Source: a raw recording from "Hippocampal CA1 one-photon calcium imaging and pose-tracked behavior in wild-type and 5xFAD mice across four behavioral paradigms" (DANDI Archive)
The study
The authors imaged dorsal CA1 in freely moving wild-type and 5xFAD (Alzheimer's model) mice in three kinds of open field and a contextual fear task, to ask how cells represent place, movement, objects and context across days, genotypes and drug treatments.

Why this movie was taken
It is one of many sessions, not chosen for its content. Mouse F11, a male 5xFAD aged 11 months, is in the fear chamber for the first time, a week before any shock or injection in this task. A head-mounted miniscope views virally expressed GCaMP6s (brighter as calcium rises) through a GRIN lens. Left: fluorescence at fixed contrast. Right: local rise above each pixel's 30th percentile in the clip, diffuse background removed, black 0 to white +33.9%; field-wide changes show only on the left. The clip runs 0-59.43 s, starting 142 s into the session; 178 frames, each averaging 10 raw frames (about 0.34 s), so faster changes are blurred. Pixels 2.5 µm; rigid motion correction; no bleaching correction stated. The mouse is not shown; scored freezing is 2.8-4.0 s, and the 2-s motion index is highest around 14-30 s, with lows at 2-4 and 36-38 s.

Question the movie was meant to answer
Which spots in the field change in calcium signal during exploration of a new chamber, when, and is there any relation to movement or freezing?

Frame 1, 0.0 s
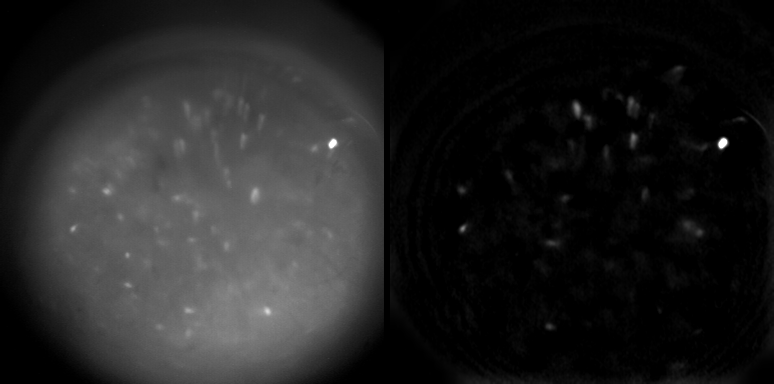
Dorsal CA1 neurons are being watched here through their calcium. Most are probably pyramidal cells, but the CAG promoter that drives GCaMP6s is ubiquitous (PMC12536318), so interneurons may be labelled too. When a cell fires, especially in a burst, calcium enters through voltage-gated channels and binds GCaMP6s, which brightens quickly and fades over about a second or more, so each flash is a slow echo of spiking. In other work, CA1 cells fire sparsely, many of them at particular places, and inhibitory interneurons keep most of them quiet at any moment. In 5xFAD mice of this age, amyloid is heavy and activity can be abnormal, though this single animal cannot show a genotype effect. The recording asks which cells become active as the mouse explores an unfamiliar, still harmless chamber.

The network is already sparsely active: one cell near the lens margin is far above its own baseline, and a scattered minority show weaker rises. Other cells, such as the oval one right of centre and a compact one lower down, are bright in raw fluorescence but barely elevated, so they probably have high expression or steady calcium rather than a current transient. The elongated spots toward the upper margin may be somata stretched by the lens or proximal dendrites. Scored freezing begins 2.8 s from now.

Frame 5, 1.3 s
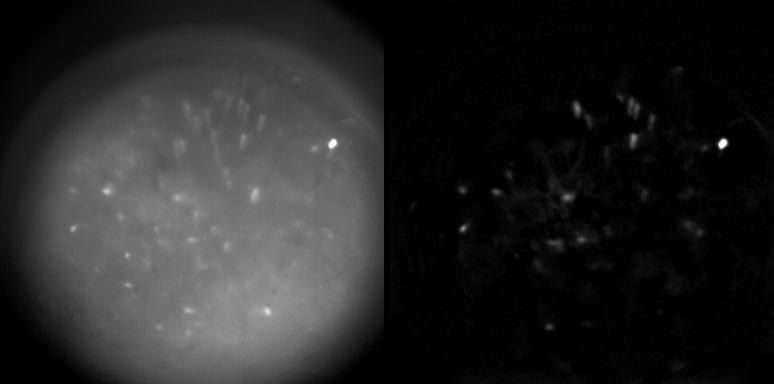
A group of CA1 cells left of centre raises its calcium together, mostly in the last third of a second. The central cell, already weakly active, strengthens. The bright cell to its left, near baseline at first, climbs from about 1.0 s, and several cells just below brighten too. A faint haze appears around them, with thin branches converging on the central cell. This probably reflects calcium in dendrites and neuropil as many processes receive shared input, blurred together by one-photon imaging. The whole field also brightens by about 17% over this interval, half of it in the last third of a second, and the lens-edge arc fades, so field-wide neuropil or a tissue or focus shift could contribute.

The cell near the lens margin stays at the display ceiling, which fits slow GCaMP6s decay or continued bursting; saturation hides which. The upper elongated cells stay raised, while a diffuse patch on the right weakens. The central rise begins over a second before scored freezing, but one coincidence cannot link them.

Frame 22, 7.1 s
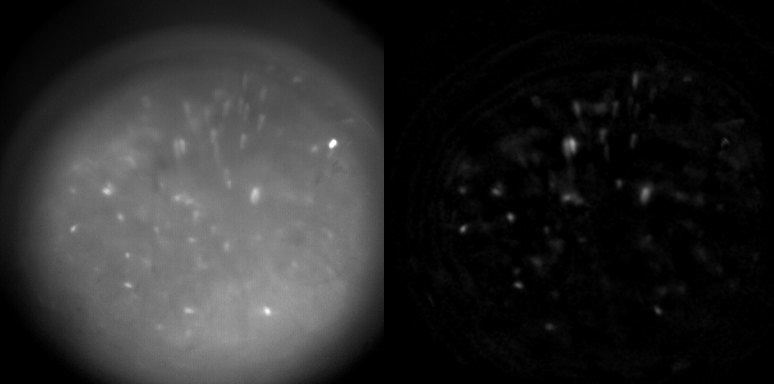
Activity passes from one small set of CA1 cells to another. The cell near the lens margin stays at the display ceiling until about 4 s, then falls almost to its own baseline by 7.1 s. This suggests its bursting has stopped and calcium is being cleared, with slow GCaMP6s unbinding stretching the tail. It remains bright in raw fluorescence, so its resting signal is also high.

The oval cell right of centre climbs gradually from about 2.4 s, so its brightness is not only expression or steady calcium, as first suggested. The broad spot left of the upper elongated group, possibly two adjoining cells, rises mainly after 4 s, while the first elongated cells dim and neighbours brighten. The earlier haze and branches had largely faded by 3.4 s.

The oval cell's rise spans freezing and continues afterward; the broad spot strengthens after it. Place, posture or renewed movement could recruit them, but one episode cannot separate these.

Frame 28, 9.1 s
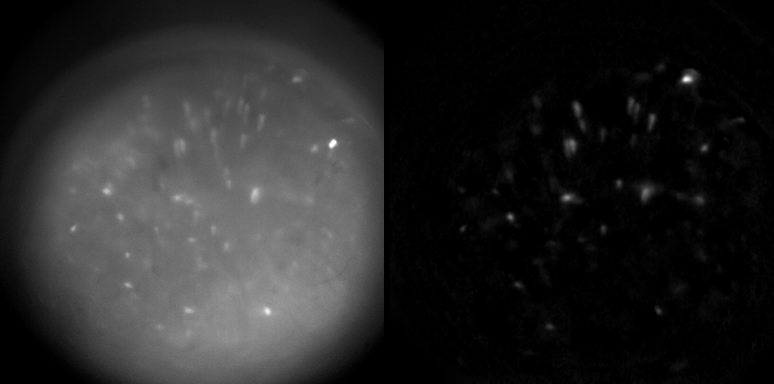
A new CA1 cell at the upper right margin of the field has started firing and keeps recruiting calcium: barely above its baseline at 7.1 s, it climbs frame by frame to become the strongest response by 9.1 s. GCaMP6s reaches its peak within a fraction of a second after a brief burst, so a climb of over 1.5 s suggests repeated spiking. The crescent beside it may be lens-edge blur or a neighbour.

Among the elongated cells, activity changes hands. The topmost one fades by about 7.7 s, two in line above the broad spot rise by 8.4 s, and others to the right follow by 9.1 s. The broad spot now shows two lobes, favouring two adjoining cells, and dims slowly. The central cell and a faint branch strengthen around 8 s, then weaken, while the cells on the left decay.

Such staggered turnover would fit place-related firing as the mouse moves, but its position is unknown and no freezing is scored here.

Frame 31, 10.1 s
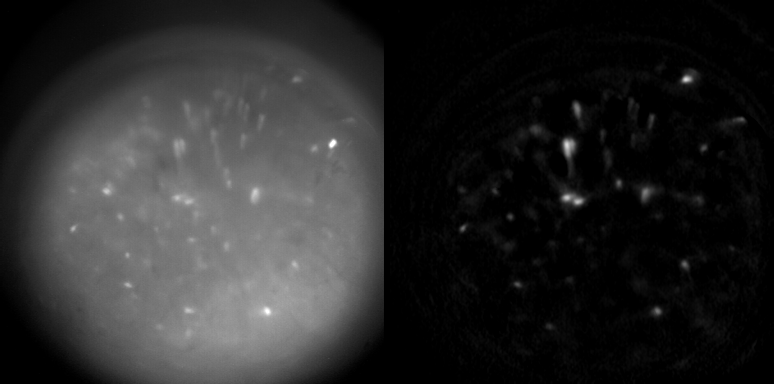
A second bout of firing recruits CA1 cells near the middle of the field. The neighbour just right of the central cell is faint at 9.1 s, joins by 9.4 s, and by 9.7-10.1 s nearly matches the central cell, which has strengthened again. They are separate peaks, so probably two cells sharing input, although one-photon blur mixes their signals.

The two-lobed spot reverses its decline and brightens, its left lobe most, while a thin tapering process below it fills with calcium. This is probably a proximal dendrite, where back-propagating spikes open calcium channels. The lens may stretch it, but its growth along with the lobes argues that it belongs to one of these cells. The faint branch reaching the central pair brightens too.

The rise is selective: the elongated cells on the right and the upper right margin cell dim, while a compact cell at lower right and an elongated structure at the right margin brighten. This local turnover argues against field-wide brightening. No freezing is scored here.

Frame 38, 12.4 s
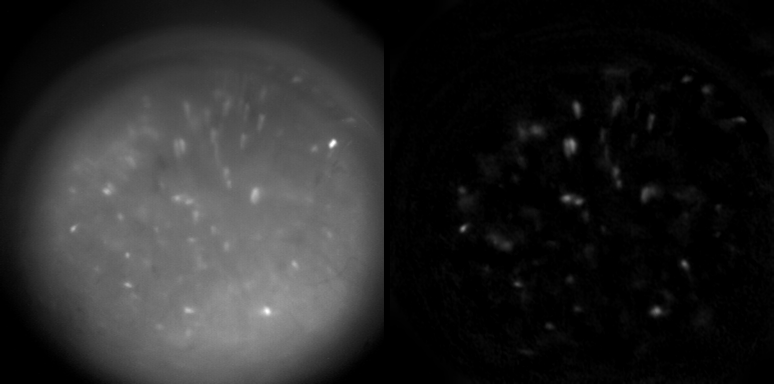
The second bout is winding down while activity moves to a neighbouring structure. The central pair dims gradually from about 10.7 s, and so does the two-lobed spot, whose thin process is almost gone by 12.1 s while its lobes remain clear. This fits a dendrite, whose small volume clears calcium faster than a soma, although a thin process also drops below visibility sooner. The upper right margin cell stays strong until about 10.7 s, then falls close to baseline by 12.4 s, a decay plausible for GCaMP6s after firing slows.

Meanwhile, a beaded strand between the two-lobed spot and the oval cell fills with calcium, becoming nearly continuous by 11.4-12.1 s before its upper part fades. It may be one cell's dendrite or several aligned cells. An elongated cell above it rises by 12.4 s, and diffuse patches on the left strengthen, probably out-of-focus cells or neuropil. This turnover occurs without scored freezing and before the high-motion period.

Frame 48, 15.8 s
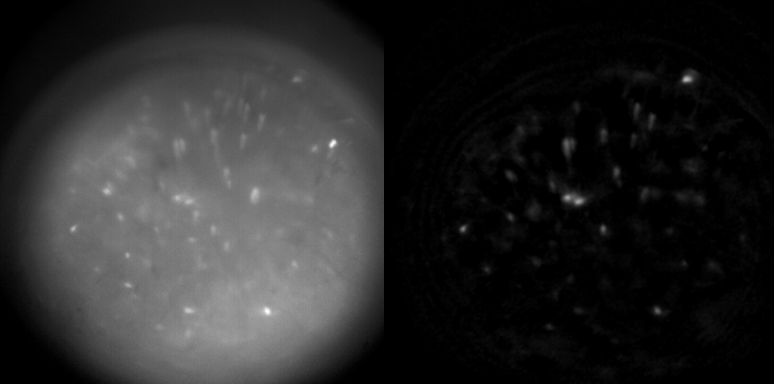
A small group of CA1 cells that fired together around 10 s becomes active again. The central pair dims until about 14.5 s, then climbs back to about four fifths of its earlier peak by 15.8 s. In the two-lobed spot, the left lobe dims to about a fifth of its peak by 14.4 s, then brightens with the central pair as its thin process refills, again suggesting back-propagating spikes entering a dendrite. The right lobe fades over the same second, so these are two cells, and only the left one rejoins the group. What looks like the same upper right margin cell returns from faint at 15.1 s to very bright. This recurrence makes shared or repeated input more likely than chance overlap.

Before that, a cell on the left fills with calcium by 13.1 s, with a process leading to a diffuse patch below, and weakens by 15.8 s. In the beaded strand, the upper bead recovers while the lower one persists, so their unequal timing favours at least two cells. The oval cell and compact lower right cell decay.

The bout falls within the high-motion period, but the earlier one did not, so movement alone does not explain it. Faint lens-edge rings allow a small tissue shift, though the cells change selectively.

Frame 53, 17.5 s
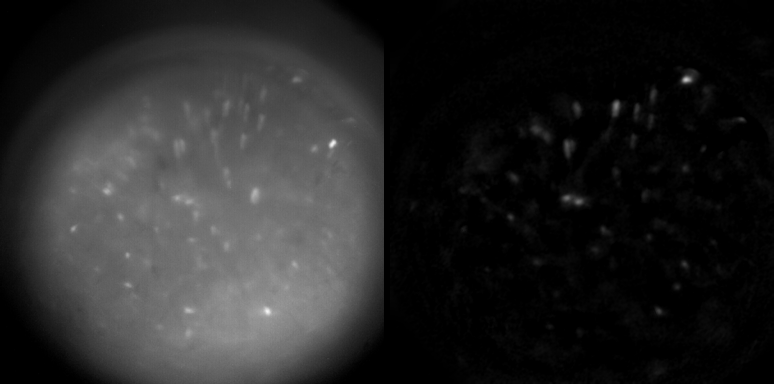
Firing spreads to the upper elongated CA1 cells while the central bout subsides. One cell right of the two-lobed spot is weak until 16.5 s, brightens abruptly by 16.8 s and is strong by 17.1-17.5 s. A faint process below it becomes visible, probably a dendrite filling with calcium. A neighbour farther right joins by 17.1 s, and the elongated structure at the right margin brightens by 17.5 s, so recruitment is staggered.

The central pair dims, while the process below the two-lobed spot peaks around 16.5-16.8 s and then retreats, repeating its earlier faster fade relative to the lobes. The upper right margin cell stays bright, suggesting continued firing. On the left, diffuse patches and a thin process strengthen briefly, then weaken, consistent with neuropil or out-of-focus cells.

The mouse remains in its high-motion period, yet some cells rise as others decay. Movement may set the overall drive, but place or other inputs probably help select which cells fire.

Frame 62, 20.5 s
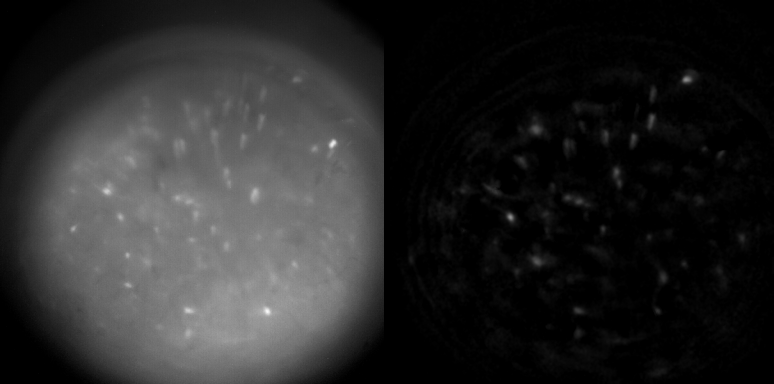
CA1 firing disperses as the earlier bouts fade: a few cells take over, none as strong as the upper right margin cell was. The central pair dims sharply by 18.5 s and recovers only partly around 19.5 s. The elongated cell right of the two-lobed spot decays by 20.1 s, while neighbours farther right strengthen around 18.1-18.5 s and two remain raised. The elongated structure at the right margin also fades.

From 19.5 s, the beaded strand refills, its lower part most, and a compact cell left of the central pair climbs to become one of the stronger responses by 20.5 s. Its build-up over about a second suggests repeated spiking. A thin curved process at lower right also emerges, perhaps a dendrite filling with calcium.

Diffuse patches and lens-edge rings increase together after 19.5 s, so a small tissue or focus shift during vigorous movement probably contributes, making the faint process and haze less certain than the compact cell. High motion continues without a uniform rise in cell activity.

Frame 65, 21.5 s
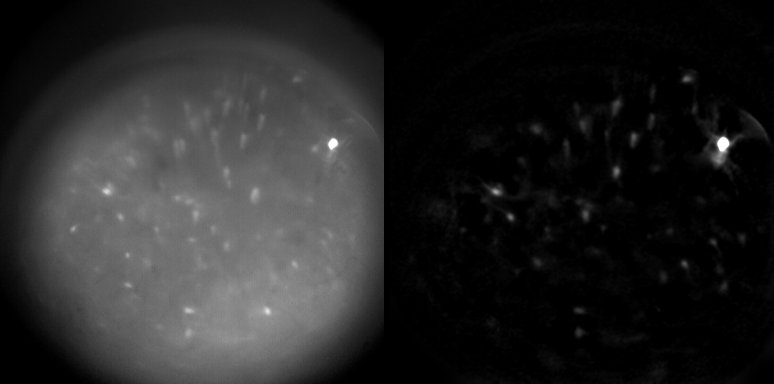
One CA1 neuron at the right margin fires a powerful burst that fills its arbor with calcium. It lies near baseline at 20.5 s, reaches the display ceiling by 20.8 s with thin branches already visible, and by 21.2 s both its unclipped rim and its branches peak. Such an abrupt rise suggests high-frequency spiking, possibly a complex-spike burst. The branches rise in step with the soma and radiate in several directions, probably dendrites invaded by back-propagating spikes. They fit basal dendrites seen end-on, though an interneuron is possible. The apparent growth of the soma is probably saturation and blur, and the neighbouring arc is probably its light scattered at the lens edge.

This is probably the cell active during the first 4 s, including freezing, so high motion alone does not explain it.

On the left, a cell and its processes brighten by 20.8 s, then weaken. In the beaded strand, the upper bead strengthens as the lower fades, again favouring separate cells. The widespread haze recedes by 21.5 s.

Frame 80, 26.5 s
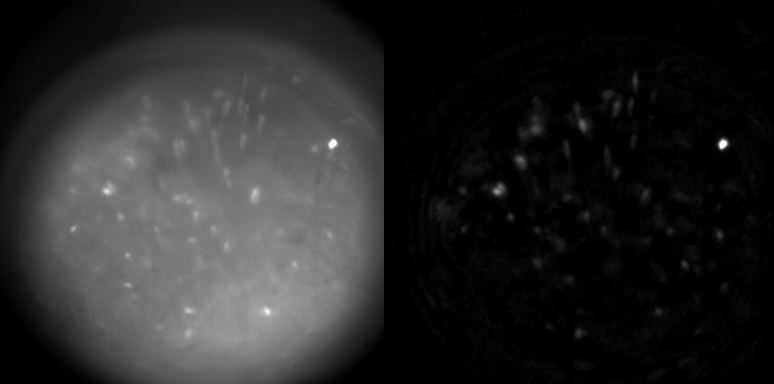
The strongly bursting CA1 neuron at the right margin is clearing calcium from its arbor much sooner than from its soma. Its branches lose half their signal in about 1.5 s, are down to a third by 23.2 s and are nearly gone by 24.5 s. The soma stays at the display ceiling throughout, but its unclipped rim takes about 2.8 s to halve. Thin dendrites have more membrane per volume, so pumps can probably empty them faster; because these are fractions of each compartment's own rise, visibility alone does not explain the gap, though continued spiking held best by the soma could contribute. The saturated core shrinks as the rim dims, and the neighbouring arc fades too, supporting scattered light.

Meanwhile, an elongated cell just above and to the right of the two-lobed spot fires by 23.8-24.2 s and fills a process curving toward the beaded strand. That process fades by 25.5 s while the soma remains raised, repeating the compartment difference. Beads then brighten at 25.5 s, and the bright left cell peaks near 24.2 s before weakening.

High motion spans all this staggered turnover, so movement alone does not explain who fires. Diffuse upper-left patches at 26.5 s may include a focus shift.

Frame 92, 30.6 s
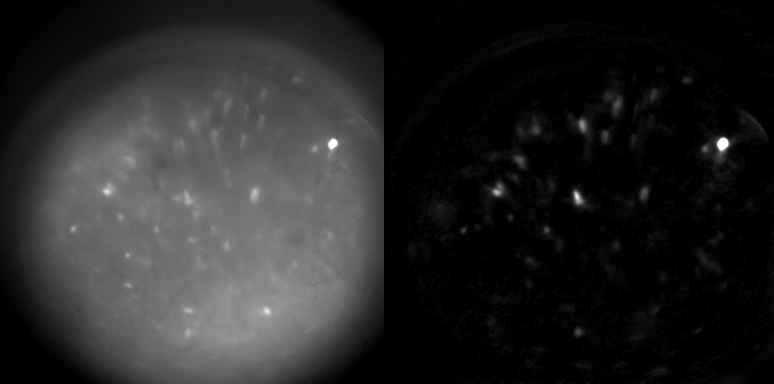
The CA1 neuron at the right margin bursts again after a long decay. Its soma falls below the display ceiling and keeps dimming until 28.5 s, so firing had largely slowed since the 21 s burst. By 28.9 s it is back at the ceiling with branches showing, which are brightest at 29.2 s; by 30.6 s they have lost about half their signal, while the soma stays at the ceiling. The earlier compartment difference repeats, probably with back-propagating spikes filling the dendrites again, and the arc's return fits scattered light.

Central cells follow. The right member of the pair brightens modestly by 28.5-29.2 s; at 29.5 s a much stronger, obliquely elongated signal with short processes appears there, then dims after 29.9 s. Its centre lies about 10 µm from that cell's usual position, and the left member goes dark by 30.6 s, so this is probably an overlapping cell, though calcium entering a proximal dendrite is possible. The two-lobed spot stays nearly dark. Instead the elongated cell just above it, which fired near 24 s, rekindles with its lower process by 29.9-30.2 s, and the oval cell also rises. Left cells peak around 28.5-29.2 s.

This staggered recruitment starts while motion is still high and continues as it drops, so it does not simply track movement.

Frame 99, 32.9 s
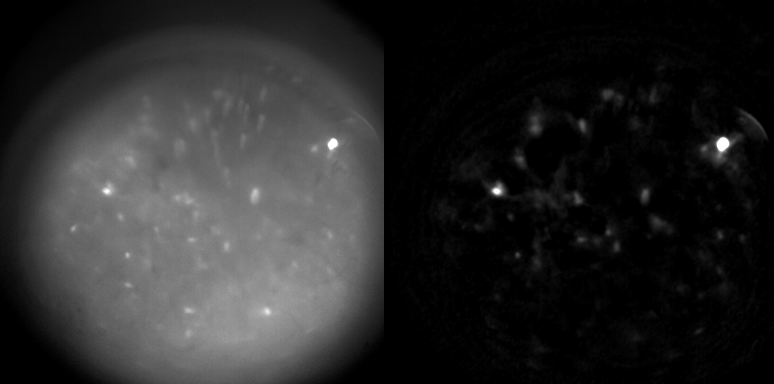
The CA1 neuron at the right margin fires again before its soma has cleared calcium from the 29 s burst. Its soma stays at the display ceiling, but its arbor reveals the new event: faint by 30.9 s, the branches strengthen slightly at 31.2 s, flare at 31.6 s with thin processes reaching up and down, then lose nearly half their signal by 32.9 s. Because the branches clear faster, they separate bursts that run together in the soma. The interval, about 2.4 s after roughly 8 s, suggests stronger drive or excitability, though three events cannot establish a trend.

Elsewhere, the right central cell decays steadily, and most upper elongated cells dim. The bright left cell strengthens from 31.9 s and climbs to the display ceiling by 32.6 s, a stronger response than at 24 s. A patch just below the oval cell emerges. Haze left of the central pair grows by 32.9 s beside a rounded dark area, perhaps neuropil activity around a vessel, though a focus shift could produce both. The 31.6 s flare falls in a lull in movement; the left cell's climb comes as motion picks up again after 32 s. No freezing is scored.

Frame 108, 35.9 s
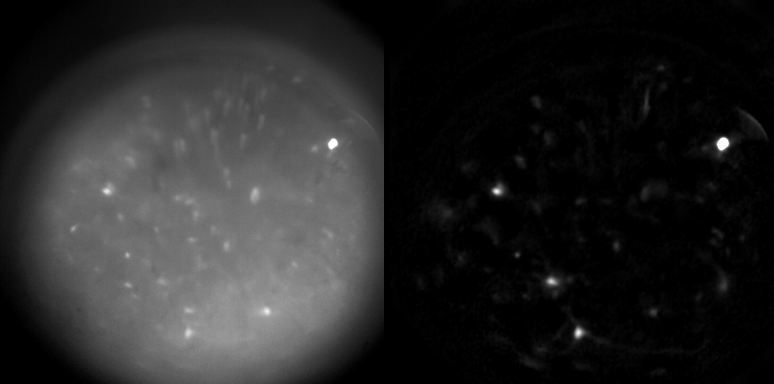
CA1 activity moves from the centre of the field to two cells in its lower part. The lower one is weakly raised by 33.6 s, holds through 34.9 s, then strengthens by 35.9 s, which suggests renewed or continuing spiking. At both steps thin processes light with it, one rising toward the other cell and one running roughly 300 µm across the lower field, so its own dendrites probably fill with calcium. So long a process would be unusual for a pyramidal basal dendrite, and an interneuron is possible. The other cell, above and to its left, is almost absent at 34.9 s but strong by 35.6 s with short, radiating processes, which begin to fade by 35.9 s while the soma persists, again fitting fast dendritic clearance after a burst. It was barely distinguishable in raw fluorescence beforehand, so a silent GCaMP6s cell can stay hidden until it fires. The process reaching toward it does not show a connection.

Meanwhile the right margin neuron stays at the display ceiling without another clear branch flare, and its unclipped rim dims. The bright left cell holds at the ceiling until about 35.3 s, suggesting sustained spiking, and only then begins to fall. The central haze disperses. Thin upper processes strengthen from 35.6 s.

Recruitment occurs just before the 36-38 s motion low, without scored freezing. Low movement can bring ripple-related firing in other work, but that cannot be tested here.

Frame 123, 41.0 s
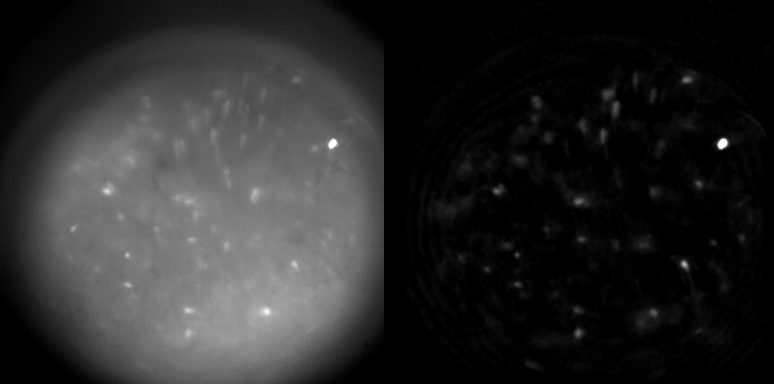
CA1 activity thins out during the motion low, then spreads across many cells as it ends. The bright left cell falls by about half between 35.6 and 37.3 s. The lower cell stays strong until 37.6 s and then decays, while the one above and to its left dims sooner, by 36.9 s. A cell below the oval cell brightens by 36.9 s and weakens after 37.6 s, so low movement does not silence the network.

From 38.3 s the upper elongated cells gradually strengthen, and the central pair rejoins at 40.3-41.0 s. A mottled patch around the compact lower right cell flares by 39.3 s and fades, probably neuropil or out-of-focus dendrites. By 41.0 s a cell above it brightens sharply with a thin descending process, suggesting a burst reaching a dendrite; a cell at the upper margin also lights.

The right margin neuron's halo and arc fade without a branch flare, and its unclipped rim dims steadily beneath the saturated core, fitting clearance. Renewed lens-edge rings suggest that a tissue shift may exaggerate the diffuse rise, and one motion low cannot establish a link.

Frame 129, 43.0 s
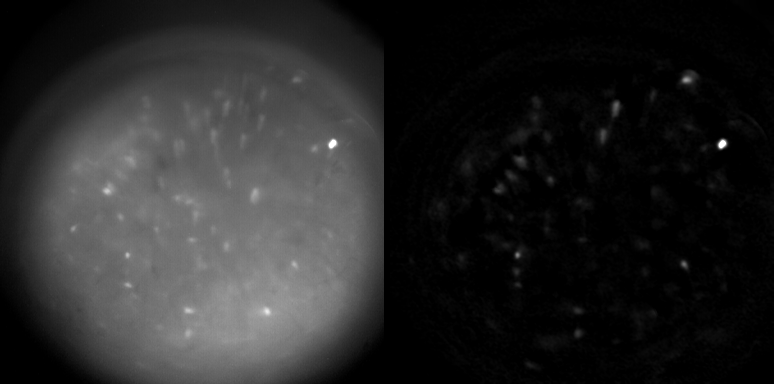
CA1 activity contracts from the widespread rise at 41 s to a smaller set of cells, mainly on the left and along the upper margin. The right central cell fades by 42.0 s, as does much of the diffuse signal. The lens-edge rings weaken too, supporting some contribution from a tissue shift.

The lower right cell loses its descending process by about 42.3 s while its soma declines more slowly, again fitting faster dendritic clearance after a burst.

A cell above and left of the central pair appears by 42.0 s, peaks at 42.3 s and is already weak by 43.0 s, probably after a short burst, though so rapid a fall could also include a focus change. Two aligned elongated cells stay raised, the upper one strongest around 42.6 s, and the upper margin cell brightens by 43.0 s with a surrounding halo. The right margin neuron shows no branch flare, and its saturated core shrinks, favouring continued clearance. No freezing is scored.

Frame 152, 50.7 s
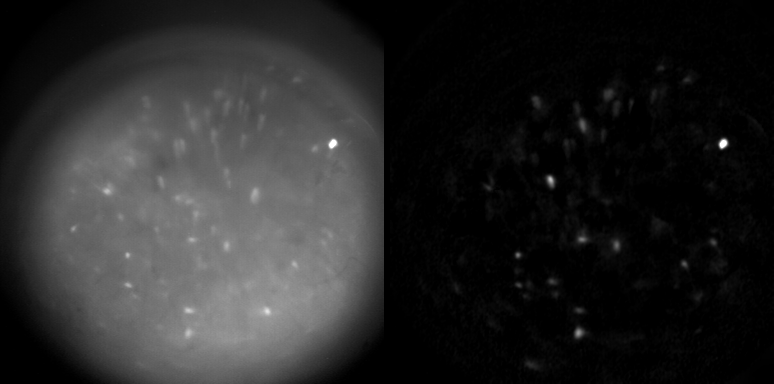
CA1 activity passes through the upper elongated cells, then one left-of-centre neuron fires a powerful burst. Several elongated cells rise by 44.3 s and take turns through 48.0 s, while the upper margin cell decays and the lower bead of the strand stays raised until about 48 s.

The left-of-centre neuron, near baseline at 48.7 s, is almost saturated by 49.0 s and shows radiating processes at 49.4 s, probably dendrites reached by back-propagating spikes. By 50.7 s they are gone and the soma has dimmed sharply. Its position matches the cell that flashed near 42.3 s, so this second rapid fall makes quick clearance after a short burst likelier than the focus change suggested earlier.

The right margin neuron's core shrinks until it drops just below the ceiling at 45.3-46.0 s, then returns to it abruptly by 46.3 s as the arc reappears. Its branches brighten too, but to only about a quarter of their 31.6 s flare, indicating a weaker burst. Meanwhile the lower cell that fired near 36 s climbs again from 44.3 s to a peak at 47.3 s, suggesting repeated spiking, and its neighbour above and to the left flashes again near 49.7 s. Two cells below the centre join by 49.4 and 50.7 s. No freezing is scored.

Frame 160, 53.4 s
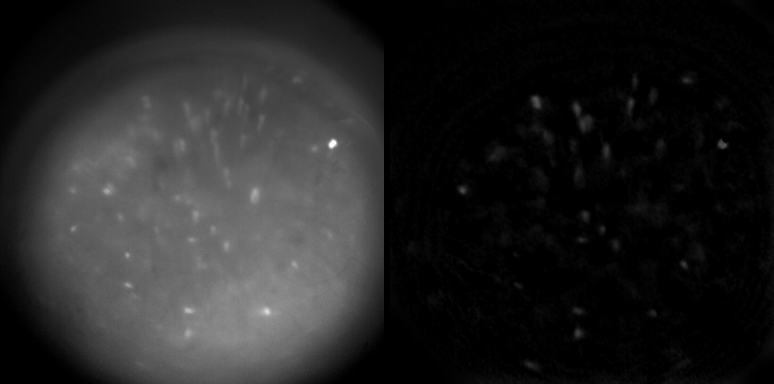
Calcium clears from the cells that burst around 50 s, while weaker activity moves to other CA1 neurons. The left-of-centre neuron, already dimming at 50.7 s, is almost at baseline by 51.7 s, which again fits a short burst. The cell near the lower margin and the two below the centre decay more gradually.

The right margin neuron stays at the display ceiling until 52.0 s, then its core appears to drop sharply, leaving only a weak, notched patch by 53.4 s. Its unclipped rim, however, had been dimming gently since about 47 s and barely changes now. The true calcium decline is therefore probably gradual; the ceiling hid its earlier part, and the abrupt, notched ending is probably an imaging effect in a very bright core. The raw cell remains very bright.

Recruitment continues at low strength. A cell between the central pair and the two fading cells emerges by 51.7 s, a cell above it strengthens by 52.4 s, and an upper left cell peaks around 52 s. Upper elongated cells on the right and a far-left cell rise by 53.4 s. No freezing is scored, so this turnover does not require it.

